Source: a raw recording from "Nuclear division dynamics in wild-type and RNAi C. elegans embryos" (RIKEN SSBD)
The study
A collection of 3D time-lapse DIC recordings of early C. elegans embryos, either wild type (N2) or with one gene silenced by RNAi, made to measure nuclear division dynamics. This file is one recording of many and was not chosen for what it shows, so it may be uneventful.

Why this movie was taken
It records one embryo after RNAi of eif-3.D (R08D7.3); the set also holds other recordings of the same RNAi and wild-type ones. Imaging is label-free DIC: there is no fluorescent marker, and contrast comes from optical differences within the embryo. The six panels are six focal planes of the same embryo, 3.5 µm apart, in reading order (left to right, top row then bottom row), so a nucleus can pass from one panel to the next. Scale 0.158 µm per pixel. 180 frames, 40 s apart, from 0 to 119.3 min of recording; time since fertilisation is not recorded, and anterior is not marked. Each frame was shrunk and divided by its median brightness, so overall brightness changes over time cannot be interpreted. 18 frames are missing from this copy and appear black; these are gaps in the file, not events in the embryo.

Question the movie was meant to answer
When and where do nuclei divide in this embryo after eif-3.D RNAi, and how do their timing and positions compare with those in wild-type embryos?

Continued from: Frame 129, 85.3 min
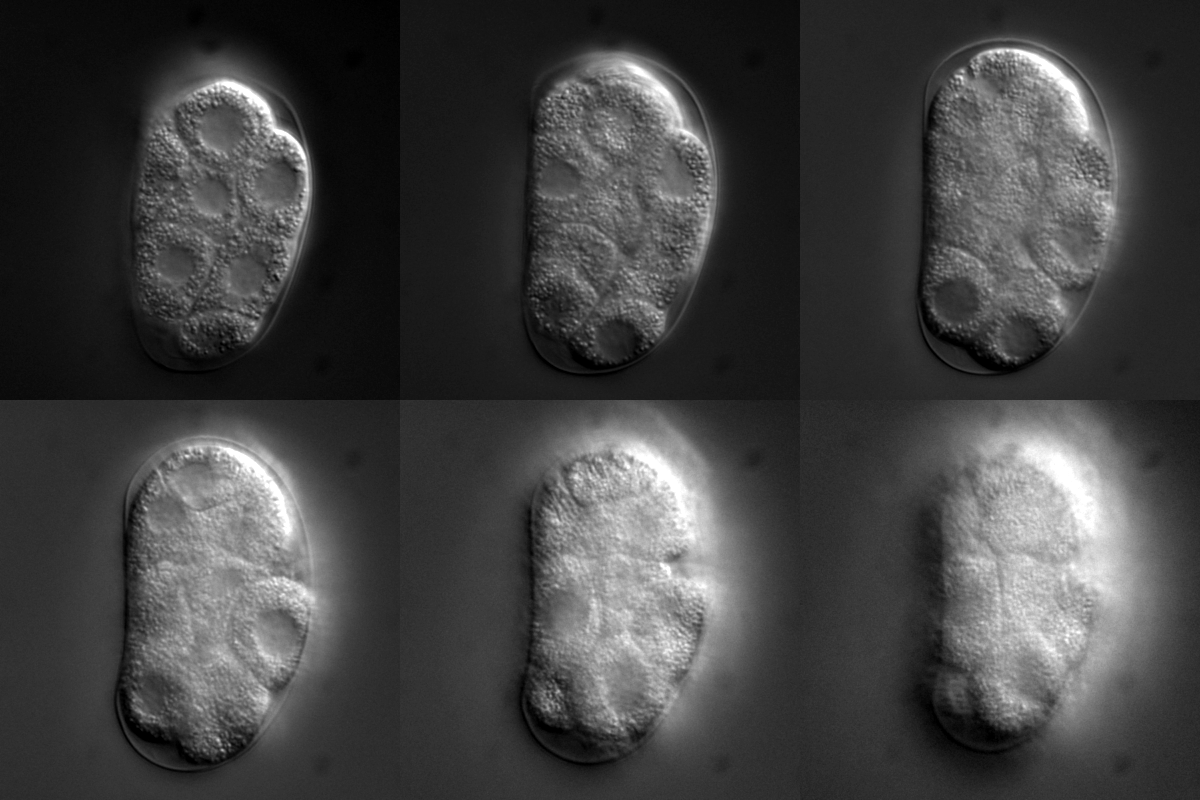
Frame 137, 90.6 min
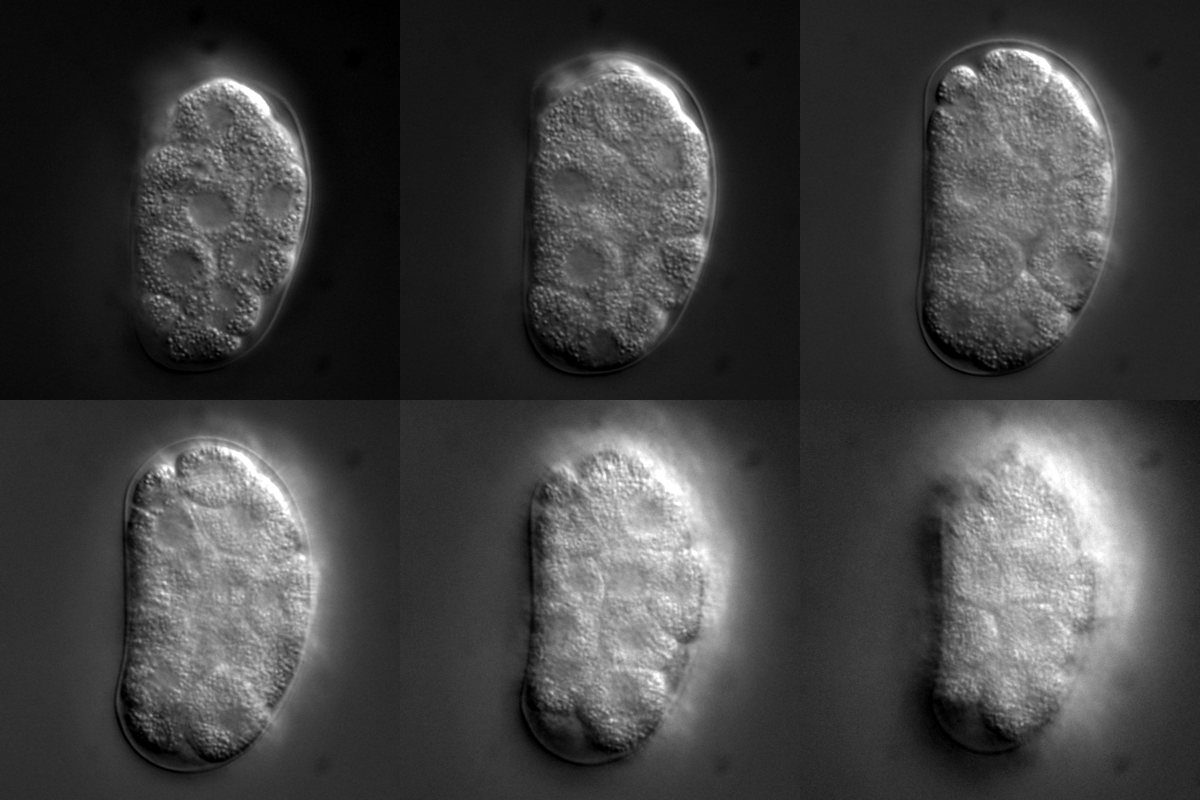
The presumed AB descendants go through their next near-synchronous mitosis, taking AB from eight cells toward sixteen. The large nuclei at the pole opposite the slow cells and along one flank stay sharp until about 86.0–87.3 min. They then lose their outlines by 88.0–88.6 min, consistent with envelope breakdown. By 90.0–90.6 min, new borders and small clear areas along the flank suggest cytokinesis and re-forming nuclei, though not every cell can be followed. This breakdown follows the last AB one by about 20 min, slightly longer than the earlier 17–18 min; wild-type cycles also lengthen, so this alone does not show an eIF3 defect.

Several shallow nuclei, probably in MS- and E-lineage daughters, remain round, and the central one enlarges, so those lineages stay in interphase. At the slow-cell pole, one large nucleus fades and a small rounded lobe appears by 90.6 min, possibly P3 dividing. Dividing cells change shape and fill gaps beneath the shell, probably as cortical tension shifts.

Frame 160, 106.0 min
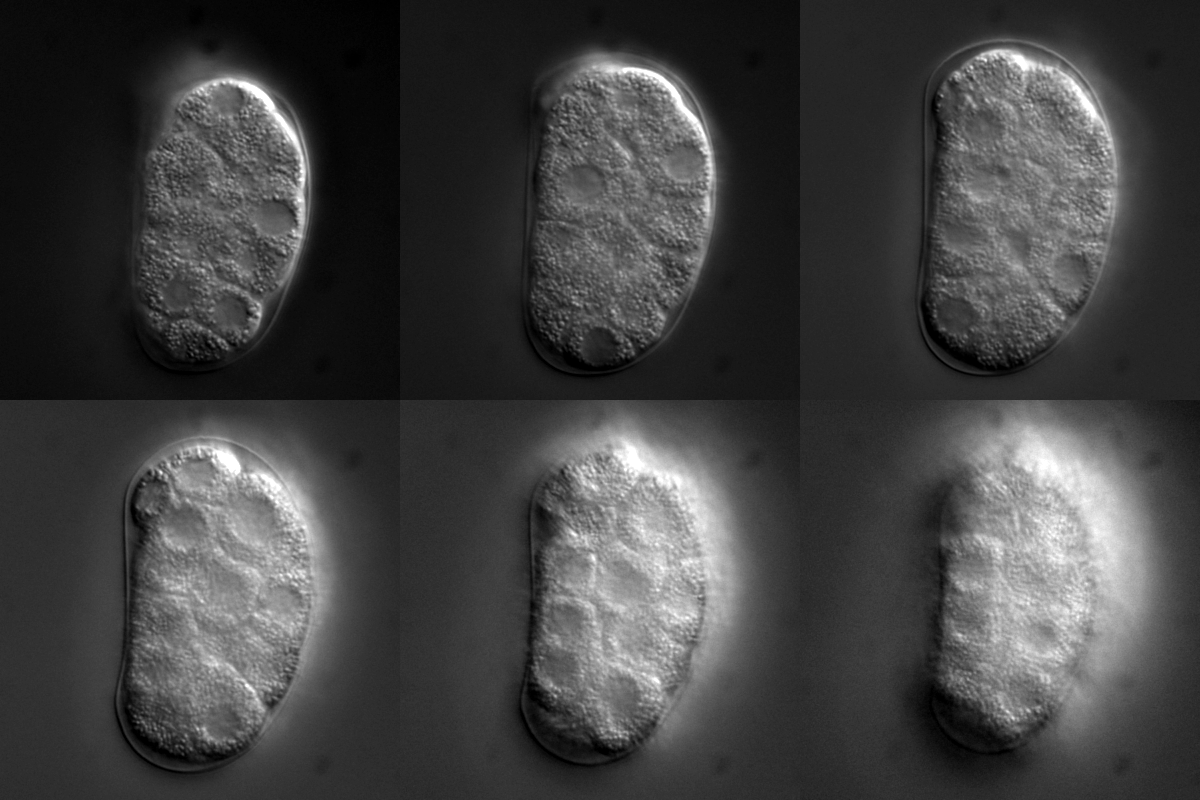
The embryo spends this interval growing the nuclei of its new AB descendants, while two neighbouring shallow cells divide on their own schedule. Small nuclei near the flank clear by 93.3 min, confirming that the last AB round produced daughters. By 106.0 min many are large discs, without widespread breakdown about 18 min after the last one.

The large central shallow nucleus, which enlarged earlier, softens from 96.0 min, is irregular at 98.6 min and gone by 100.6 min. Its neighbour away from the slow-cell pole fades at nearly the same time. Oblique and transverse borders by 103.3–106.0 min, with a small nucleus in that region, suggest cytokinesis. The pair are probably MS daughters, about 20 min after MS furrowed. A nearby nucleus one plane deeper stays sharp, perhaps in an E daughter; wild-type E daughters delay division while ingressing, though no ingression is evident here.

The small polar lobe persists as a cell with a nucleus, supporting P3's division into P4 and D. Lineage-specific timing still survives eif-3.D RNAi.

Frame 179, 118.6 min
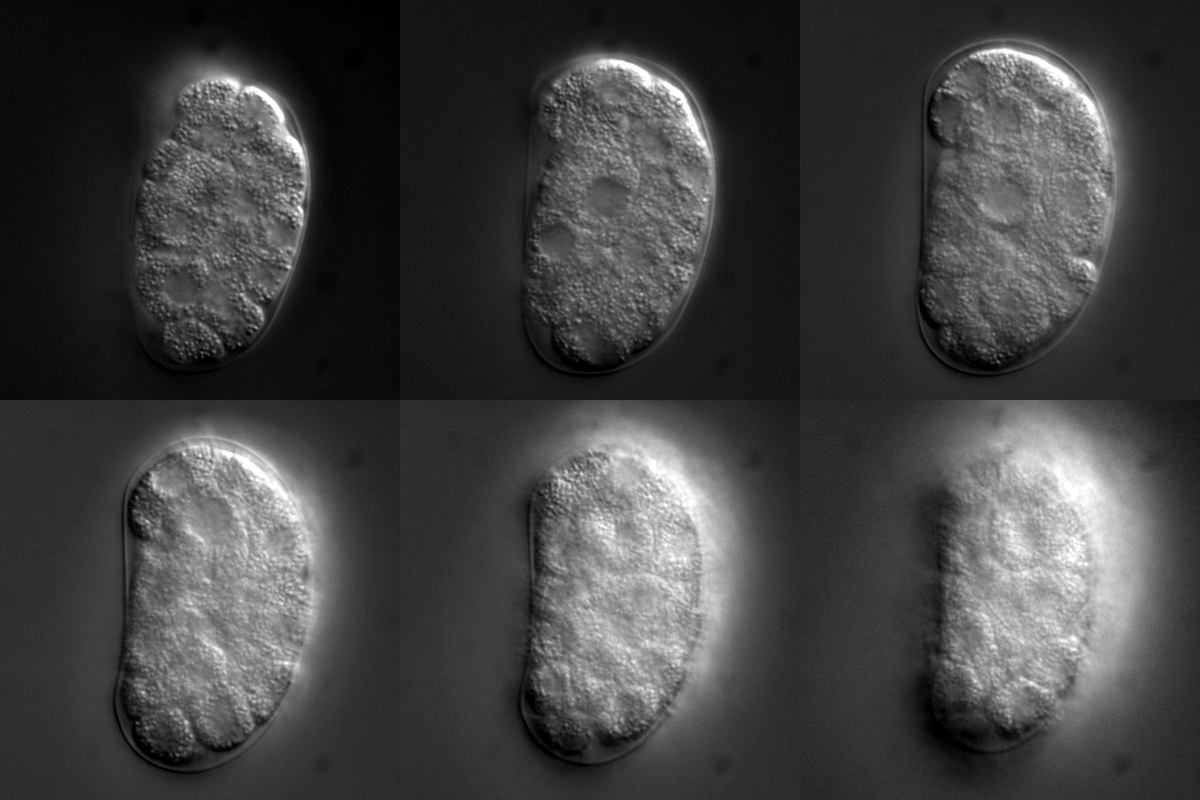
The presumed AB descendants enter another near-synchronous mitosis, probably taking this lineage from sixteen toward thirty-two cells, while the E daughters appear to move inward. AB nuclei remain large discs through 112.0 min and many still at 114.6 min. By 116.6–118.6 min most along the flanks and deeper planes have faded, consistent with envelope breakdown; the nucleus at the presumed anterior tip is among the last. Clefts deepen between rounded cells there, but new daughters are not resolved. About 27–29 min separate this from the last AB breakdown, against roughly 20 min before; wild-type cycles also lengthen.

The two nuclei of presumed Ea and Ep stay sharp about 40 min after E divided. The shallow one moves from about 8 to 13–14 µm from the ventral surface between 106 and 115 min, also shifting toward the next deeper plane, and the other from about 10 to 14–15 µm by 118 min. In wild type, Ea and Ep have a long cycle, 40–42 min (PMC4152275), and internalise from about the 26-cell stage by apical constriction (PMC10081768). This fits the start of gastrulation, although coverage of their outer surfaces is not resolved.

Near the slow-cell pole, large nuclei fade around 110–114 min, possibly as C daughters divide, while the small polar cell keeps its nucleus.

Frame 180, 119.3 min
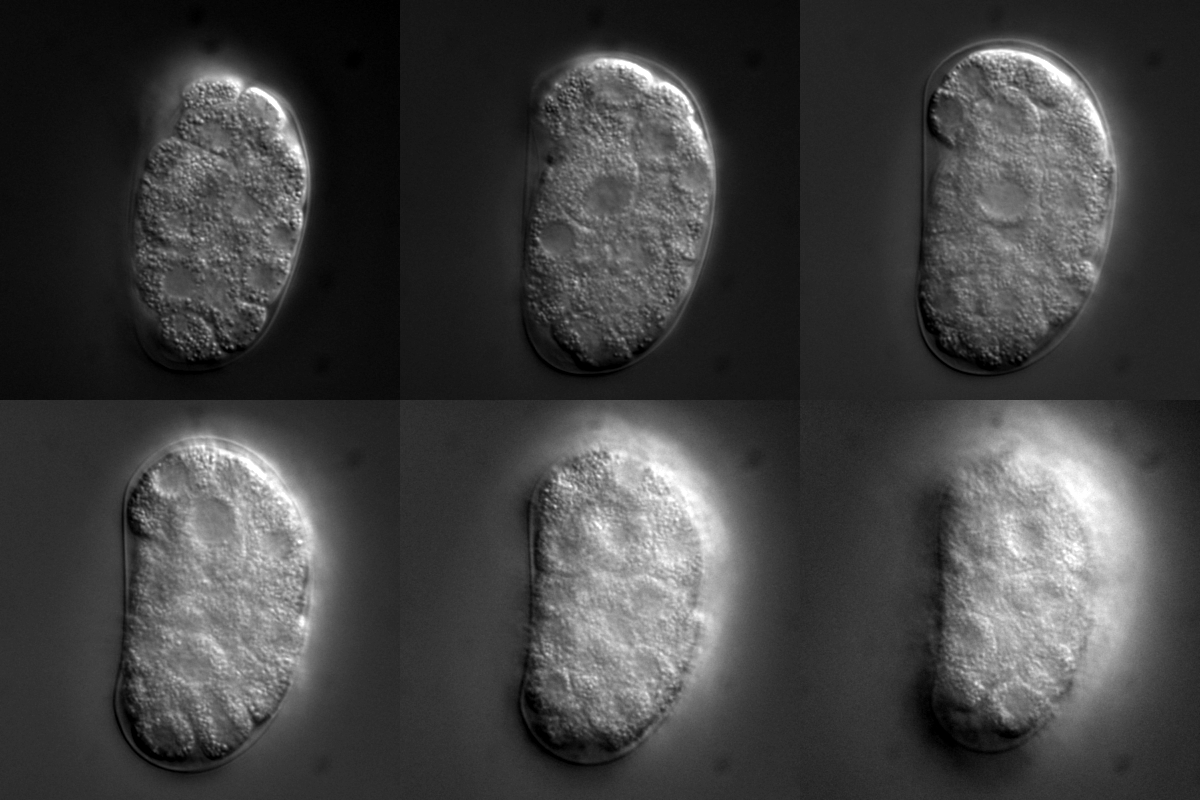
The presumed AB descendants are probably moving from mitosis into cytokinesis as the recording ends. At the presumed anterior tip, rounded cells become wedges separated by straight radial clefts within 40 s, consistent with new membranes or with neighbours pressing together as cortical tension falls. Small clear areas become distinct along one shallow flank and in the deepest anterior cells. They are probably separated chromosome sets or re-forming nuclei, although a slight focus change could also sharpen them. Daughters cannot be paired or counted, so completion of the 16-to-32 AB step is unproven.

The central nucleus, probably in an E daughter, and its flank neighbour stay round and sharp, so not all lineages have joined this round. The central one makes no clear further move in 40 s but remains well inside the ventral surface, so the inward shift is not a brief flicker; whether its cell is fully covered by neighbours cannot be seen. The small polar cell, probably P4, also stays undivided. Despite eif-3.D RNAi, division order therefore remains broadly lineage-specific to the end.

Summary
The zygote uses actomyosin flow and microtubule pulling to become polarised, then divides into lineages that each keep their own clock. The cortex ruffles and forms a deep pseudocleavage furrow (0–5 min). The pronuclei meet at 9.3 min, and by 12 min they have centred and rotated as the furrow relaxes. Envelope breakdown by about 14 min leads to an off-centre cleavage (18–19.3 min) into a larger AB and smaller P1. AB furrows at about 34–34.7 min and P1 has cleaved by 37.3 min. ABa and ABp lose their envelopes at 48.7–50 min, EMS follows at 53.3–54.7 min and P2 at 58–58.7 min, giving eight cells by about 61 min.

Later AB-lineage rounds begin near 67–68, 86–88.6 and 114.6–118.6 min. MS, E and C enter mitosis in turn between about 73 and 81 min, and P3 probably near 87–88 min. From about 106 min the presumed E daughters' nuclei move inward from the ventral side. Maternal proteins and translation probably support this programme. The proteins themselves are invisible in DIC, so knockdown strength is unknown. Individual identities become provisional after the 12-cell stage.

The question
The movie answers this largely. Division times and relative positions are clear to about the 12-cell stage: first cleavage displaced posteriorly, AB before P1 (34–37.3 min), the AB pair before EMS and P2 (48.7–60.7 min), then all four AB granddaughters (67–71 min) before MS, E and C (73–84 min). Later rounds are visible, but not every daughter can be followed. AB-lineage breakdowns are spaced about 18, 18, 20 and 27–29 min apart.

Order, orientation and asymmetry match wild type, but the pace is slower than in two wild-type recordings of the same dataset. First furrow to AB breakdown takes about 13 min here and 11 there; AB to ABa/ABp breakdown takes about 18 min here and 15 there; EMS lags the AB pair by about 5 min here and 3–4 there. A similar stretch at successive steps fits reduced translation, but a cooler recording would do the same. The temperature is not recorded, and one embryo cannot separate these causes.

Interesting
The pseudocleavage furrow nearly bisects the zygote at about 5 min, and one side relaxes later than the other (9.3 min). This could mean unusually strong or uneven contractility, or a shape effect of the curved embryo. A second eif-3.D embryo also starts with a deep furrow, but the wild-type recordings checked begin after this stage, so a link to eIF3 is weak. Furrow depth and NMY-2::GFP could be compared across many RNAi and wild-type embryos.

The early cycles run roughly a fifth slower than wild type without losing lineage order. Uniform slowing could come from limited synthesis of cyclins and other regulators, or simply from temperature. The difference is clear in these recordings; its cause is not. RNAi and control embryos filmed side by side at one temperature, with translation measured, would decide.

The presumed Ea and Ep nuclei stay sharp for about 40 min after E divided and move from about 8–10 to 13–15 µm from the ventral surface (106–118 min). This fits the long E cycle and the onset of gastrulation known in wild type, so endoderm specification may have survived; crowding by dividing neighbours could also push the nuclei inward. The shift is clear, but full internalisation is not shown. An end-3 or elt-2 reporter with membrane and myosin markers, followed for longer, could decide.

